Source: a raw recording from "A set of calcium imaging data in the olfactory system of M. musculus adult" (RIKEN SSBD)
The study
In vivo two-photon GCaMP imaging of the adult mouse olfactory system (sensory neuron cell bodies, their axon terminals in glomeruli, and mitral/tufted cells), comparing activity during nasal airflow and during odors at several dilutions.

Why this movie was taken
It is one recording of many, not chosen for what it shows and possibly uneventful. It films olfactory bulb glomeruli, with the signal inferred to come from mitral/tufted cell dendrites (GCaMP variant not recorded). The stimulus is an increase in nasal airflow (rates unknown) under artificial sniffing, one cycle per about 0.6 s (inferred). A related file in the set used amyl acetate. Both panels show the same 497 x 24 µm strip (0.66 µm per displayed pixel). Top: fluorescence in gray, fixed contrast, lightly smoothed. Bottom: dF/F against the mean of 36-41 s, 4 µm blur: black no change, red +30%, yellow +80%, white +150% or more, blue -25%, cyan -50%. 265 frames, 0.106 s apart, each the mean of 3 scans, cover 36.0-63.9 s of a 70 s recording. Stimulus times are not recorded; onset near 43 s is only inferred from other trials, and the end is unknown. No motion or bleaching correction, so tissue shifts or drift can appear as dF/F changes.

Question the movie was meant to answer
Does fluorescence in this strip change when nasal airflow is increased, and if so where, when and in which direction?

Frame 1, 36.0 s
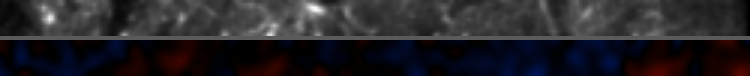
The mitral and tufted cells are at their resting level under artificial sniffing, with no glomerulus standing out as active. In this strip their apical dendrites probably branch into tufts inside glomeruli, and GCaMP in them reports calcium entering during synaptic drive and spiking. The gray panel fits this: fine, mottled neuropil with a few thin processes and bright spots (possibly dendrite segments or cell bodies), and darker gaps that could be vessels or borders between glomeruli.

Each glomerulus is known to collect axons from sensory neurons expressing one odorant receptor. Those axons release glutamate onto the tufts, while periglomerular and short-axon interneurons inhibit both the terminals and the tufts. Some sensory neurons also respond to air pressure, so faster airflow could excite some glomeruli even without odor, while inhibition, or sensory neurons that airflow suppresses, could lower calcium in others. The experiment tests which of these happens here.

The dF/F map shows only weak, scattered rises and dips, mostly well under 30%. This moment lies inside the 36-41 s reference period, so values near zero are expected and do not mean the cells are silent. The patches could be sniff-locked calcium fluctuation, noise or slight tissue movement; one frame cannot separate these.

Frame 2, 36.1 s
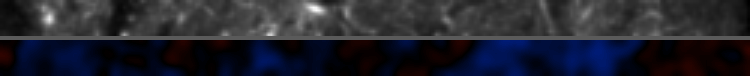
The tufts remain at baseline, and no glomerulus has been recruited or clearly suppressed. Calcium signal dipped slightly, by about 5-9%, along a continuous stretch of about 100 µm on both sides of the thin oblique process, roughly the width of one or two mouse glomeruli, while tissue just beyond stayed at or slightly above its mean.

If the dip is neural, the dendrites sharing that territory may be between bouts of sniff-driven input, with calcium being pumped out and GCaMP releasing what it had bound. One step of 0.1 s is only about a sixth of a sniff cycle, but a loss of about 5% in that time is small enough for GCaMP to follow. Tissue movement could mimic it, although the dendrites have not shifted measurably between these frames. A sniff-locked origin would need the dip to recover and return about every 0.6 s. Since this is still the reference period, it says nothing yet about increased airflow.

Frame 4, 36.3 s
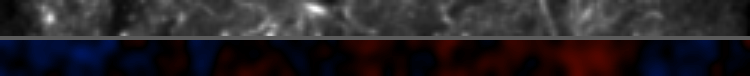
The tufts are still at baseline, but the territory that had dipped has now swung above its mean, so the fluctuation is quick and reverses. The neuropil there sank a little further for another 0.1 s, then rose within a single frame from about 10% below its mean to about 8% above. The rise is strongest over about 30 µm beside the thin oblique process, where the neuropil brightens in place. Tissue just beyond it slipped slightly below its mean, and the opposite end of the strip stayed low, so this is not a uniform change in brightness.

A fast upstroke suits GCaMP well. One inhalation may have driven glutamate release onto tufts sharing a glomerulus, letting calcium in through receptors and voltage-gated channels. Breathing or heartbeat could also move brighter dendrites into focus, but the dendrites keep their positions through the swing. A sniff-driven rise should decay more slowly and recur near 36.9-37.0 s; this single swing cannot settle it.

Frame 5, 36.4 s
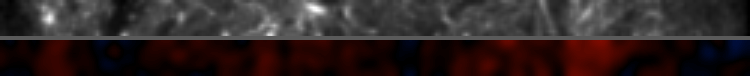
The tufts are still at baseline, but calcium has now risen slightly along most of the strip. The neuropil at the far end from the oblique process, which was about 4% below its mean 0.1 s ago, is now about 3% above it. The territory beside that process has climbed a little further, from about 8% to 11% above its mean, instead of falling back, and only the tissue at the opposite edge has not risen above its mean.

Holding for a second frame fits GCaMP's slow calcium release better than flicker does. A shared rise could mean one inhalation is driving many glomeruli at once, since airflow reaches sensory neurons expressing many receptors, with their different strengths and delays making the rise uneven. The dark gap near the far end, possibly a vessel or glomerular border, stays close to zero, as expected if the signal comes from dendrites. A small focus shift could also lift several regions together, so a repeat about one sniff later is still the useful test.

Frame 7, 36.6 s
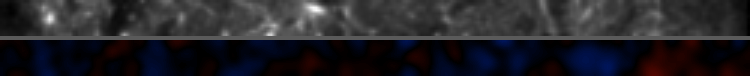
The tufts remain at baseline, and the shared upward swing is running down, over several frames rather than at once. The territory beside the oblique process fell from about 11% above its mean to 1% at 36.5 s, 5% below by 36.6 s and 10% below by 36.7 s. The rise took about 0.2 s and the fall about 0.3 s. The far end of the strip sags with it more weakly, while the tissue just beyond, flat or low during the upswing, is now about 3% raised.

A fast rise and slower fall are what synaptic calcium entry followed by pumping and GCaMP unbinding would give, and a small swing like this is within reach of a fast variant. The oblique process and the neuropil keep their layout, with a faint second strand beside the process in both states, so the dendrites in the focal plane have not visibly changed. Breathing or heartbeat movement is therefore less likely, though not excluded.

The troughs are about 0.5 s apart, close to one sniff. Breathing could have a similar period, so rhythm alone would not prove synaptic drive.

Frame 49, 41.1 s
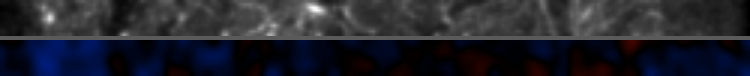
The tufts are still at their resting level after several more sniffs. No glomerulus has moved to a lasting new level, and the neuropil and its processes keep the same layout, so there is no airflow response yet.

The territory beside the oblique process has kept its rhythm, swinging between about 11% below and 11% above its mean every 0.60 s. Over the latest cycle it jumped to its peak within about 0.2 s, stayed up for two frames, then fell over the next 0.3 s to a trough at 41.0 s, about 0.6 s after the last. A fast rise, slower fall and return in the same place fit repeated synaptic drive from sensory axons, with calcium cleared between sniffs. In another trial of this field the swings fall at the same times, as a clocked artificial sniff would impose and the animal's own breathing would not.

The tissue just beyond was about 5% low while this territory was high. Over the baseline cycles it peaks weakly, nearly 0.2 s later, so its glomerulus probably follows at a later sniff phase. An airflow effect should change the size, timing or average level of this rhythm.

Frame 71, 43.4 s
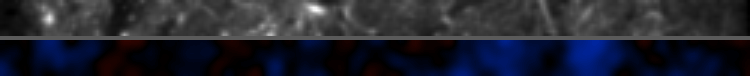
The tufts are still riding the sniff-period rhythm, and no glomerulus has settled at a higher or lower level, although 43 s is the inferred airflow onset. Beside the oblique process, the neuropil climbed from about 12% below its mean at 42.8 s to 11% above it at 43.0 s, held for about two frames, then sank to about 11% below by 43.4 s. That swing matches the one at 36.3 s, so the present low is the usual trough rather than suppression by airflow.

The territories do not peak together: the patch beside the process peaks at 43.0 s, the far end of the strip at 43.1 s, and the tissue beyond the patch rises weakly at 43.2 s. This order also appears in the average baseline cycle, so the glomeruli probably receive sniff input with different delays. The rise took about 0.2 s and the fall about 0.4 s, which again suits calcium entry and slower clearance. If airflow has increased, its effect has not yet appeared; the next inhalation, due by about 43.6 s, is the one to watch.

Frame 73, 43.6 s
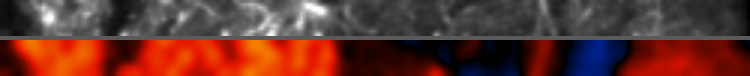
The tufts at the end of the strip far from the oblique process have been strongly recruited, the first rise clearly larger than the baseline rhythm. Between 43.4 and 43.6 s, two territories went from near their mean to roughly 15% and then 35-40% above it. The dark gap between them rose much less, and the response stops sharply at the edge of the next rounded territory, as expected if glomeruli receive separate inputs. Dendrites and bright spots there brighten in place, so calcium entry explains this better than movement.

Faster airflow is probably driving their sensory neurons harder, by pressure or residual odor, releasing more glutamate onto the tufts. The rise begins on the next expected inhalation, consistent with a single stronger one. The opposite end rose more weakly, to about 18%, one frame later.

The patch just beyond the process did the reverse: at the phase when it normally peaks 11% above its mean, it stays about 9% below, and the neuropil on the process's other side also loses its peak. A missing sniff peak is the first sign of suppression. A thin second strand beside the process brightens, so a dendrite there has probably been recruited.

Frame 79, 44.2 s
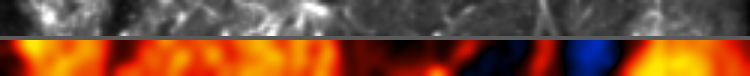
The tufts are holding a raised calcium level between sniffs, so the response now outlasts a single inhalation. The two territories recruited first peaked near 50% at 43.7 s, sagged to roughly 30% above their mean at 44.0 s, then rose again to at least their earlier peak by 44.2 s. That 0.6 s cycle fits repeated inhalations, each bringing glutamate before the dendrites have cleared the previous calcium.

The opposite end was late rather than weak: its neuropil climbed until 43.9 s, barely dipped, and now averages about 60%, reaching nearly 80% in places. Slower sensory input or longer-lasting tuft excitation could explain this, so calcium there builds up across sniffs.

The patch beyond the oblique process stayed low through the whole cycle, deepest at 44.0 s at about 18% below its mean, and reached only about 11% below at its sniff peak. Interneuron inhibition or reduced sensory input becomes more plausible. The neuropil and the streak inside the patch keep their positions, and the second strand beside the process stays bright alongside the excited territories, as a recruited dendrite would. A focus shift is therefore a weak explanation.

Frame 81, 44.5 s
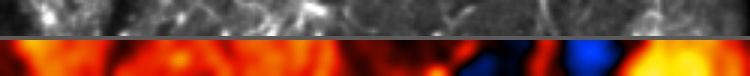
The tufts are now responding in different ways to the same airflow. The two territories recruited first peaked at 44.2-44.3 s, about 0.6 s after their last peak, and by 44.5 s have eased to roughly 40-45% above their mean, as expected when dendrites begin clearing calcium after an inhalation. The opposite end is still at its height, averaging nearly 70% and about 80% in its core, so its excitation probably arrives later or lasts longer.

Between the process and that active end, a rounded patch about 30 µm wide is sinking again, to about 16% below its mean and 20-25% in its core. The process and neighbouring tissue kept their shape meanwhile, which makes a focus shift unlikely. Interneurons driven by the active glomeruli may be inhibiting these tufts, or airflow may be reducing their sensory input. With odors, falls in tuft calcium nearly always come with falls in glutamate input (PMC8059884), which favours the second. The low comes back at the sniff period, so the sniff rhythm survives on a lowered level. Calcium imaging alone cannot separate inhibition from lost excitation.

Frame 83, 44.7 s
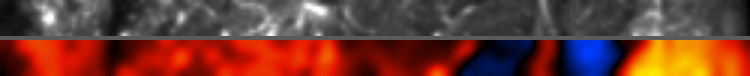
The tufts are clearing calcium between inhalations, and the decline now includes the slow end of the strip. The two territories recruited first fell from roughly 40-45% to about 28% above their mean, while the dark gap between them returned to under 10%. The opposite end slipped from about 80% to 65% in its core, so its excitation is not simply a plateau; it starts falling about a frame later and keeps more of its calcium. The dendrites keep their layout, which favours calcium extrusion over movement. The early territories have returned to the same level as in their 44.0 s trough, so each inhalation is being followed by a similar clearance and the held calcium is steady for now.

The rounded patch beside the process stays about 16% low, about 20% in its core, and the neuropil on the process's other side sits just below its mean without its usual sniff peaks. Suppression therefore persists while excitation wanes, as slow interneuron inhibition or reduced sensory input would allow. The process itself stays raised between these lows because a second thin strand beside it remains bright, so a dendrite of an excited cell probably passes through here.

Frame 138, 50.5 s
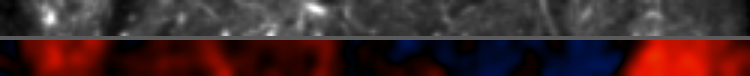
The tufts have lost most of their airflow response over about 10 sniffs, but still follow each inhalation. In the latest cycle, the first recruited territory went from about 7% to 23% above its mean and its larger neighbour from about 3% to 15%, well below the 50% peaks of the first strong response. The opposite end fell from nearly 70% on average to roughly 15-25%. It still lags, staying raised at 50.5 s while the others decline. Most of this loss came within about 3 s; the level has been nearly flat since about 48 s.

Sensory neurons may be adapting, or interneurons may be reducing glutamate release and tuft excitation. An end to the airflow would not readily leave such a steady, raised level.

The rounded patch beside the process is no longer held low through the cycle: its sniff swings returned from about 46 s, and it now dips about 10% and rises about 7% above its mean, still short of its 11% baseline peaks. That fits partly fading suppression. The streak inside it and the process beside it have their earlier shapes; the streak dimmed and recovered with the patch, and the second strand by the process has faded with the excitation.

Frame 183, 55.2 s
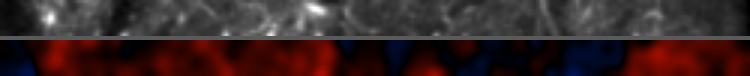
The tufts are close to their pre-stimulus level at each trough, but still carry a small airflow response on top of the sniff rhythm. In the two territories recruited first, calcium falls to about zero at 54.8 s and peaks about 12-13% above the mean at 55.1 s. The smaller one has lost about half its height since 50.5 s, while its larger neighbour has changed little. The opposite end keeps a residue, ranging from about 6% to 20% above its mean over the last two sniffs. It still reaches its trough a frame late, though in this sniff it peaks with the others.

Sensory adaptation or presynaptic inhibition under continuing airflow could produce this slow decay. Airflow may be ending, but the patch beside the process suggests that it has not ended yet: it dips about 13% at 54.8 s and rises only about 4% above its mean by 55.1 s, against about 11% before the stimulus. Most of its peaks since 51 s have been this low, so a weak suppression is still being held. The patch swings at the sniff period with its neighbours, which fits common sniff input.

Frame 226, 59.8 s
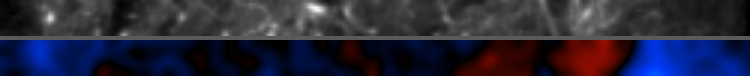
The tufts excited by airflow have fallen below their pre-stimulus level, while the patch that was held low has recovered a strong sniff rhythm. The switch came near 55.5 s: within one sniff the patch's peak jumped from about 4% to 13%, then to 18-19%, and neuropil on the process's other side regained its peaks too. From about 55 s the excited territories declined together, passing below their mean at 56.0-56.2 s, and the once slow end reached about 15% below by 58 s. Airflow probably returned to its lower rate near 55.5 s, releasing the patch at once while calcium drained from the others.

Over the latest cycle, the first recruited territory stays about 9-18% below its mean, its larger neighbour about 2-9%, and the slow end about 13-18%. The patch rises to about 18% at 59.2 s, falls about 7% below its mean by 59.6 s and is up again by 59.8 s.

The low could be an after-effect of strong drive: adapted sensory neurons or lingering inhibition would lower calcium in the excited tufts. The patch now exceeds its earlier peaks, perhaps a rebound. The streak and processes keep their baseline layout, and the unexcited middle of the strip is only slightly low, so drift or bleaching explains little of this.

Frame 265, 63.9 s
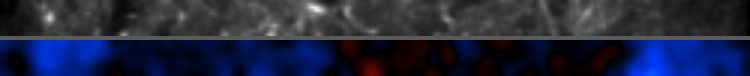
The tufts excited by airflow remain below their pre-stimulus level in these last frames, while sniff-locked activity continues around them. The patch beside the process and, more weakly, neuropil on its other side jump from about 5% below their mean between 63.3 and 63.4 s, the patch to about 14% above it, hold for about two frames, then drop below it again by 63.8 s. The first recruited territory follows the same cycle from a lower level, about 6% below its mean near 63.5 s and 16% below at 63.8 s, so its sniff input persists. The once slow end stays about 14% low, and its rhythm is about half its baseline size.

This low has lasted about 7 s with little recovery, which suits sensory adaptation or lingering inhibition. Its sharp border with the still-active patch argues against uniform bleaching, and the unchanged layout of dendrites argues against focus drift.

Overall, airflow probably excited three territories strongly from 43.5 s, then weakly until about 55.5 s, and suppressed the sniff-driven calcium of the patch over the same period. Whether the patch lost sensory input or was inhibited cannot be told from tuft calcium alone.

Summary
Mitral and tufted cell dendrites receive glutamate from sensory axons within glomeruli, while interneurons restrain both. Calcium entering the tufts is read here as GCaMP fluorescence. From 36.0 to 43.4 s, the tufts stayed near rest with swings every 0.60 s, up to about 11% either side of the mean in a patch beside an oblique process. The swings fall at the same times in another trial of this field, so they follow the artificial sniff rather than free breathing. From 43.5 s, two neighbouring territories rose to about 50% by 43.7 s. A third, at the opposite end, rose a frame later but further, averaging nearly 70% (about 80% in its core) by 44.5 s, and carried calcium across sniffs. The patch beside it lost its sniff peak at 43.6 s and fell 16-18%, over 20% in its core.

All three excitations shrank within about 3-4 s to a weaker, rippling plateau, while the patch regained small swings. Near 55.5 s the pattern switched: the patch's peaks jumped from 4% to 13-19%, and the excited territories sank through baseline at about 56 s. The third stayed about 15% low, over 20% in places, from 58 s to the end. Increased airflow therefore probably lasted about 12 s, from 43.5 to 55.5 s.

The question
Yes: fluorescence changes in both directions. Three territories rise from 43.5 s, two at one end of the strip and a larger, longer response at the other; the patch and, more weakly, the neuropil across the process lose sniff-driven signal over the same 12 s. After 55.5 s the signs reverse. Sharp borders, brightening in place and the unchanged layout of dendrites support neural change over movement. A strand that seemed to double the process is present throughout and brightens about 50% with airflow; in an odor trial its partner brightens more, so different dendrites are recruited rather than the focus shifting. Because stimulus times are unrecorded and there is no constant-airflow control, linking these changes to airflow remains an inference. It is plausible, since sensory neurons differ in mechanosensitivity and airflow evokes glomerulus-specific responses in other work (PMC13116878).

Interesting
1. The third territory drops below baseline after its plateau ends, and its rhythm halves, while the neighbouring patch swings more strongly than before. Adapted sensory neurons or lingering inhibition could explain this. Confidence that it is neural is fairly high: in the odor trial of this field the third territory returns nearly to baseline although it was driven harder, while the first territory drops about 20%. Image sensory terminals and tufts together, with a calcium-insensitive reference dye.

2. Territories differ in time course: two follow individual sniffs closely, while the third peaks later and retains more calcium. It already lagged the patch by nearly 0.2 s at rest. Receptor-specific airflow sensitivity, input delay or longer tuft excitation could cause this. Confidence is high for the difference, low for its cause. Repeat at several flow rates with faster imaging, comparing terminals with tufts.

3. The patch is suppressed during airflow and released within one sniff. Confidence in the suppression is fairly high, in its cause low. The odor trial drove the third territory above 100% without lowering the patch, so activity in that neighbour alone does not suffice. Reduced sensory input is attractive, because suppressed tuft calcium usually accompanies reduced glutamate (PMC8059884), but inhibition from other glomeruli remains possible. Image glutamate on the same tufts, then block GABA receptors locally: lateral inhibition should weaken, whereas reduced sensory input should also appear in the axon terminals.

